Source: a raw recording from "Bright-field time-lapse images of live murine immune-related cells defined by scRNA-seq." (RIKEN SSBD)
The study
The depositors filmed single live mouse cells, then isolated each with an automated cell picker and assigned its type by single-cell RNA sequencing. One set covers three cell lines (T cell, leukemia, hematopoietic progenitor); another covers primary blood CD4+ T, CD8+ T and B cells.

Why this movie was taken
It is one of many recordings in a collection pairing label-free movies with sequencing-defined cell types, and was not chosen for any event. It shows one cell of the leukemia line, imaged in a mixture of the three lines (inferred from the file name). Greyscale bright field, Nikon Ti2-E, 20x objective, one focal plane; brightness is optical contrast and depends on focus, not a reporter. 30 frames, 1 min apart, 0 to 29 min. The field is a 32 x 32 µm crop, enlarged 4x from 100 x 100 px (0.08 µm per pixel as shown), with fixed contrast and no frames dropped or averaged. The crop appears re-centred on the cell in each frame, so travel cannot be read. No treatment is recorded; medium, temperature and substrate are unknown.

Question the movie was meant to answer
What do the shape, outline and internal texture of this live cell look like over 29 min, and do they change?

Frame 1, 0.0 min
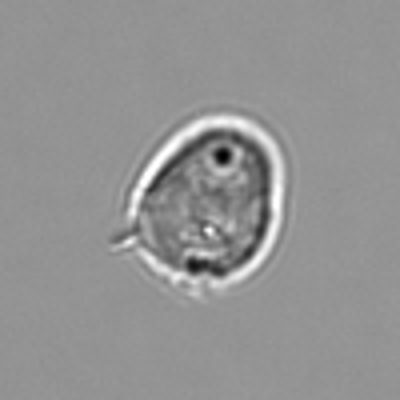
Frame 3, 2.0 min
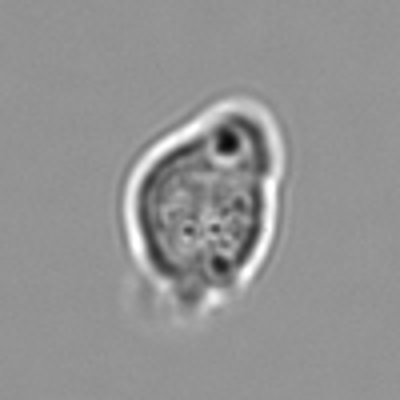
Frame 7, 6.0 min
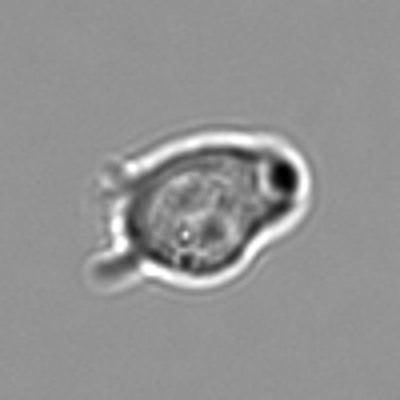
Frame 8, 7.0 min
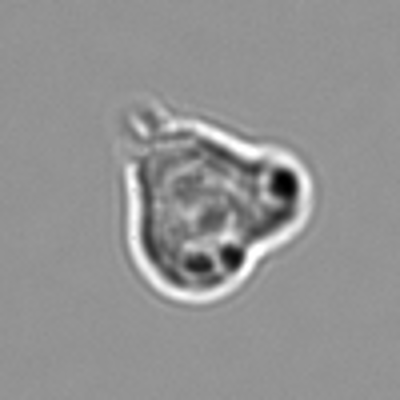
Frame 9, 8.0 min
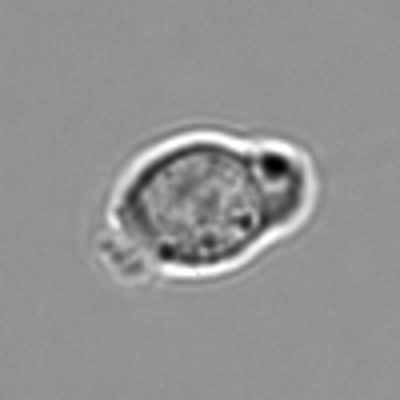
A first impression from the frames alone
One inclusion marks the rear through turns, recoils and rounding for 25 min. Seen: a single dark body of about 1.5-2 µm stays at or near the trailing pole while the front process changes position, the lobe comes and goes, and the body rounds at 9 and 16 min. It usually trails the larger steps; the 22 min turn is a partial exception. Known: in migrating leukocytes the centrosome and lysosomes often lie in or near the uropod. Inference: it may be a lysosome-related vacuole tethered to a stable rear, or a lipid droplet kept there passively by the nucleus. If such a body usually marks the rear, it could give a label-free readout of polarity in this line.

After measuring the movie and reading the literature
Dark body rides at a leukemia cell's rear
In one crawling mouse leukemia cell a dark body about 1.5-2 micrometres wide lay behind the cell's centre in 14 of 15 larger steps over 25 minutes, but it did not follow individual turns, moved inward when the cell finally rounded up, and had no counterpart in the two other crawling leukemia cells opened.

Two tests that the wider claim needs came out against it. The body does not follow turns: shifting headings in time scores nearly as well (p 0.24), and body angle does not correlate with the smoothed rear direction (r -0.12 to 0.15). And neither of two other motile leukemia cells carries such a body. Identity, tethering and cause cannot be tested in unlabelled bright field.

What holds is narrower. In one cell, from 0 to 25 min, the body lies behind the centroid in 14 of 15 steps of at least 2 um, and in 13 of 15 or 14 of 17 with other definitions of the centre. The exception is a body-first backward step at 15-16 min; the steps at 5-6 and 21-22 min are oblique. At two partial roundings the body stays 5-6 um off centre and the next step goes away from it. After 25 min all four steps go body-first, so the full movie gives 14 of 19, and the body moves from 5.1 to 1.4 um from centre and fades. That round cell is probably drifting, but this is inferred.

Could the processing have produced it? The crop is re-centred, so I recovered travel from the background pattern. A free particle in a sister movie stays fixed after correction, and round cells move only about 0.3 um per step, so re-centring does not make the result. Enlargement cannot create the body, and no frames were averaged. One focal plane does matter: the dark rim adds to the body at the pole, and fading at the end may be defocus. In several frames the body is separate from the rim and 1.2-2.0 um wide. This is one movie of a large collection, picked after viewing, with its window ending just before the body-first steps.

The best account is a large inclusion in a stable uropod-like lobe of a cell with a persistent heading. In one sister cell a similar lobe without a body lies at the rear in 16 of 17 steps; in the other, 6 of 9. Neither passes the shift test, so the lobe is only a candidate label-free sign of polarity.

The nearest paper opened, PMC13503823, shows endo-lysosomes at the uropod of mouse T cells; PMC8184920 shows lysosomes there in dendritic cells. What is left as new is one unlabelled body followed for 25 min in one cell. The record does not mention it, and no source paper was found.

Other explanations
1. Endolysosomal body actively held at the rear. For: lysosomes gather at the uropod in dendritic and T cells; body off centre at two partial roundings. Against: no identity marker; one large body, not a cluster; it leaves when the cell rounds. About 25-30%.
2. Lipid droplet, phagosome or engulfed debris held by crowding. For: strong contrast, round shape, inward movement after polarity loss. Against: no identity marker; no direct evidence of crowding. About 55-60% with other passive cargo.
3. Optical effect of the curved pole. For: rear lobes in other cells have dark caps and the body merges with the rim in many frames. Against: frames 1-3, 19-20 and 22 show it apart from the rim with a bright surround; at 27-28 min it lies inside the outline. Below 5% as a full account, but it inflates size and darkness at the pole.
4. A fixed body position that happens to lie opposite a persistent heading. For: p 0.24 and no turn correlation. Against: it sits in the lobe opposite the thin processes in many frames (by eye, not scored). Not excluded; about 15%.
5. At 25-29 min, real reversal with the body leading, rather than drift after detaching. Drift favoured by the round outline without processes and by +x travel of an HPC from the same plate; whether the two shared a well or time is unknown. Drift about 70%.

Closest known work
PMC13503823 (passages opened), nearest: endo-lysosomes gather at the uropod of migrating mouse CD8+ T cells, and labelled cargo vesicles hold position for up to 5 min. Same: vesicular bodies kept at the rear of an amoeboid leukocyte. Differs: labelled identity, chemokine, many cells, shorter tracking. Left as new: only one unlabelled large body followed for 25 min in one leukemia-line cell.
PMC8184920 (passages opened): lysosomes at the uropod of migrating mouse dendritic cells promote myosin II activity. Differs: dye and antibody, collagen.
PMC8595366 (passages opened): a strong HL60 rear resists reversal through RhoA/myosin II. Same: stable rear. Differs: no inclusion, channels.
PMC9179490 (abstract only): centrosome rearward of the nucleus in Dictyostelium.
PMC8487646 (abstract only): Rab7b links lysosomes to myosin II in dendritic cells.
PMC2808253 (abstract only): microtubules needed for uropod stability in T cells.

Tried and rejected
Turn-following: rejected. 'Small granules show no rear bias': withdrawn, because the overlay shows most detections are on the dark rim; at a stricter threshold only 40 remain in 19 frames (mean -1.7 um on the body axis), too few and unvalidated. Residual-shape lobe detection picked fronts and processes in several frames; its counts, including 10 of 17 for plate14_84, are not relied on. Darkest-point tracking without gating jumped to another body in frame 26. Ungated darkest-pole tracking lowers the lobe result to 14 of 17 in plate14_84 and 4 of 9 in plate2_53; gated tracking follows the lobe by eye in plate14_84 and mostly in plate2_53. The lobe result in plate14_84 also fails the shift test (p 0.14; plate2_53 p 0.66). The HPC shows no rear bias of a dark pole (5 of 27 gated, 14 of 27 ungated), but it may be drifting. Duplicated frames excluded. Direction of thin processes was judged by eye only.

